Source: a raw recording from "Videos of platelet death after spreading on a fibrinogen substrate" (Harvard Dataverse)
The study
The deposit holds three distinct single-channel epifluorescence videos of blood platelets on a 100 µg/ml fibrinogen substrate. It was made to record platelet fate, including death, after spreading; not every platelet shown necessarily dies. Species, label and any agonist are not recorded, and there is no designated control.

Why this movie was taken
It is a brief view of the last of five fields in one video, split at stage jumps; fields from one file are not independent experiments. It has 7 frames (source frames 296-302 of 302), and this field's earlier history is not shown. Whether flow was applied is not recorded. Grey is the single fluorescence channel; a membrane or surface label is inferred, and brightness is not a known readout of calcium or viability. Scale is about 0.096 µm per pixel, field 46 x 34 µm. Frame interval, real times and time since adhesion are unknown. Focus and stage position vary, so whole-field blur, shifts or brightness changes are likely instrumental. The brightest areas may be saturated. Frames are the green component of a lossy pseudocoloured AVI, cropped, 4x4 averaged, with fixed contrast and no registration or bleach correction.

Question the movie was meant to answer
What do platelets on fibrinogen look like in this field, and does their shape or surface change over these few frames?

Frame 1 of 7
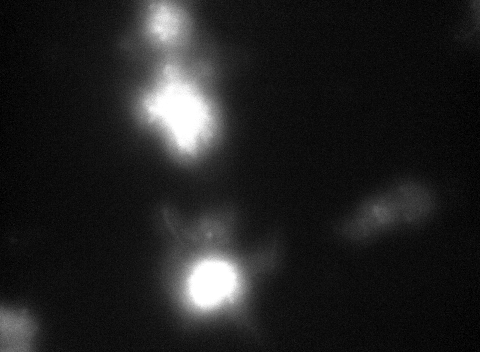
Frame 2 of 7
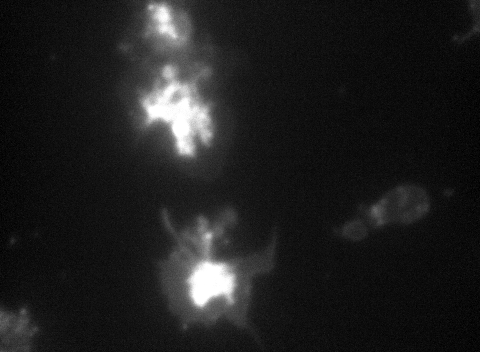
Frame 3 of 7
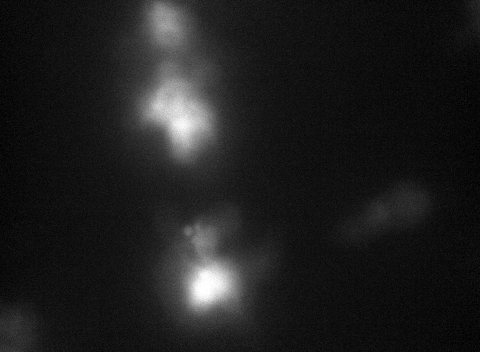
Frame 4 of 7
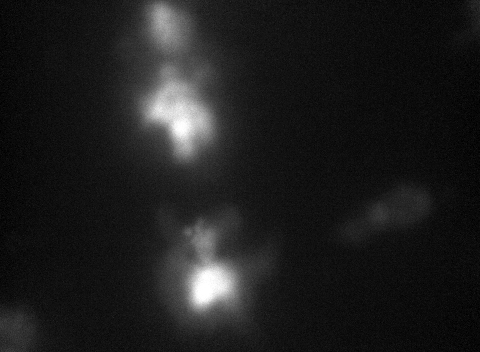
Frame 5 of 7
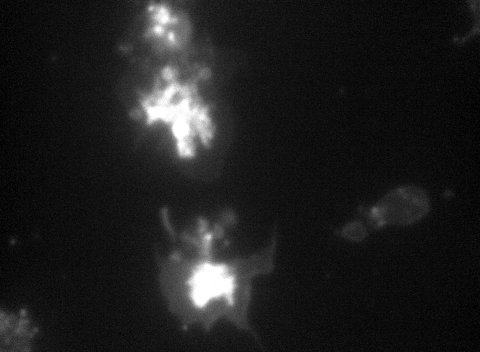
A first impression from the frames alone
A curved process loses its inner half while its outer rod stays in place, with small beads near the lost stretch. Frame 2 shows a continuous curved process reaching back to the thick centre. In frames 5-7 only the outer rod remains, in the same place, and a few small bright beads lie near the former root. A simple retraction should shorten a process from its free tip, but here the tip stays and the root goes. Inference: the proximal stretch may have severed or pearled into beads, as membrane tubes can when their actin core is lost, leaving the distal part pinned to fibrinogen. That would be a way for a platelet to leave a fragment behind. Lifting of the root out of the focal plane remains possible, and the change falls in or around the blurred frames 3-4, so its course is unseen.

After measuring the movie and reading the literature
Platelet arm loses its base, tip stays
On one spread platelet, the stretch seen joining a thin curved arm to the cell body in one sharp frame was missing in the next three sharp frames while the outer arm stayed in place; whether it broke, pulled back or moved out of focus cannot be told.

The decisive test, a focal stack through the event, cannot be run, and the blurred frames give mixed evidence. The claim is therefore limited to one process on one platelet.

The platelet in the lower part of the field has a flat sheet, a saturated thick centre and a thin curved arm beside a knobbed extension. In frame 2 the arm appears to run back toward the centre; in frames 5-7 only its outer part is visible. The inner 2.4 um falls from 90.5 to 68.9, 68.1 and 68.1 grey levels while the outer rod goes from 53.5 to 57-59. Subtracting blur-matched later frames leaves a narrow ridge beginning where the rod ends; subtracting later frames from one another leaves nothing there. The rod stays within about 1 px.

Several results count against a simple reading. The inner stretch is sharp in only one frame. Frame 1 fits better without it, and frames 3-4 fit better overall with it, although all these fits are poor. The peak residual, 28.1, is little above 26.5 found between frames 5 and 6 beside another saturated mass. Ridge contrast at the junction is weak. Light missing from the stretch is not recovered within 15 px, but control regions lose some light too.

Breakage or release followed by withdrawal is my leading inference, at about 0.45. A root lifted or swung out of view, or a separate process touching the rod in frame 2, together are as likely. Pearling is poorly supported: the bead gains 11-20% of the lost light, lies to one side and had a forerunner. Actin, adhesion and separation are untested.

Compression and 4x4 averaging are unlikely to make or erase a 25-pixel ridge consistently in three frames, but they could hide a thin remaining link. Saturation hides the destination, and the short excerpt hides the history.

Root-only loss was seen in 0 of 5 other movies. In one, scippingflow_field1, a stem steady in the measured frames 8 and 10-13 becomes segmented at frame 14 during fragmentation of a neighbouring sheet; intensity variation rises from 0.12 to 0.24, then 0.30 by frame 20. The gap is modest, and brightness of the upper segment also rises. Isolated rods in scipping_field3 stay static.

The record has no paper and does not mention this. The nearest opened work describes breakage and pearling of anchored retraction fibres in migrating cells; rupture and fragmentation of platelets on fibrinogen under hemin is also known. What is left as new is a possible single case at the root of a platelet process.

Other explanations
1. Root lifted or swung out of the plane, still attached: about 0.25. For: unstable focus, parts at several heights (a bead near (188,231) is sharp only in frames 3-4), better overall fit of frames 3-4 with the stretch. Against: complete absence in all three later sharp frames, no recovered halo to r=15 px. A lift of several micrometres or a swing over the saturated core is not excluded.
2. A separate mobile process or fold crossing or touching the rod's end in frame 2 only: about 0.2. For: parallel stub and arch nearby, weak junction contrast, frame 1 does not establish it. Against: residual begins at the rod's end and follows its direction.
3. Proximal pearling into the visible beads as the main fate: about 0.05. For: bead compaction; segmented stem elsewhere. Against: 11-20% of the light, offset position, beads partly present before.
4. Focus blur in place, registration, display or compression artefact: about 0.05. Against: matched controls and three agreeing later frames.

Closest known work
Nearest opened: PMC7617726 (passages; review). Retraction fibres anchored to the substrate degrade and detach, leaving migrasomes; retractosomes form when fibres break and the membrane pearls. Same: an anchored tube may lose its link and stay behind. Different: migrating cells; here a spread platelet, and the outer rod does not bead. What is left as new is only a possible single platelet case with loss at the root.
PMC12794464 (passages): platelets on 100 ug/ml fibrinogen with hemin form filopodia, swell and rupture, with fragmentation and microvesicles. Same substrate; the agonist here is unknown. Its Figure 5 caption describes live imaging of such platelets; passages read do not describe root-first loss.
PMC7281675 (passages): a filopodium first attaching and detaching during platelet spreading by interference reflection; supports the detachment rival.
PMC4776100 (keyword passages only): filopodia in platelet spreading; nothing on root loss in what was returned.
PMC5459805, PMC6012506 (not opened, search openings): ballooning and microvesiculation of platelets.

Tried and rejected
- Whole-frame phase correlation alone: local fits with blur were used instead.
- Blur in place as the whole cause: a rod-shaped residual remains.
- Rod recoil as evidence of released tension: shift within about 1 px, not claimed.
- Dating the loss with blurred frames: the result is mixed and partly adverse (frame 1 better without, frames 3-4 better with the stretch by zone MAE), not claimed.
- Beads as the full fate of the stretch: light budget fails.
- Automated search in five movies: it recovered the main event (107 px, 25 px long). Inspected top hits in field 1 were focus or brightness changes; field 2 hits were not inspected closely, and frames 34-42 of scippingflow_field3 were excluded.
- Not run: the null with event placements removed; a real focal-stack test; full-resolution source frames (not available here).

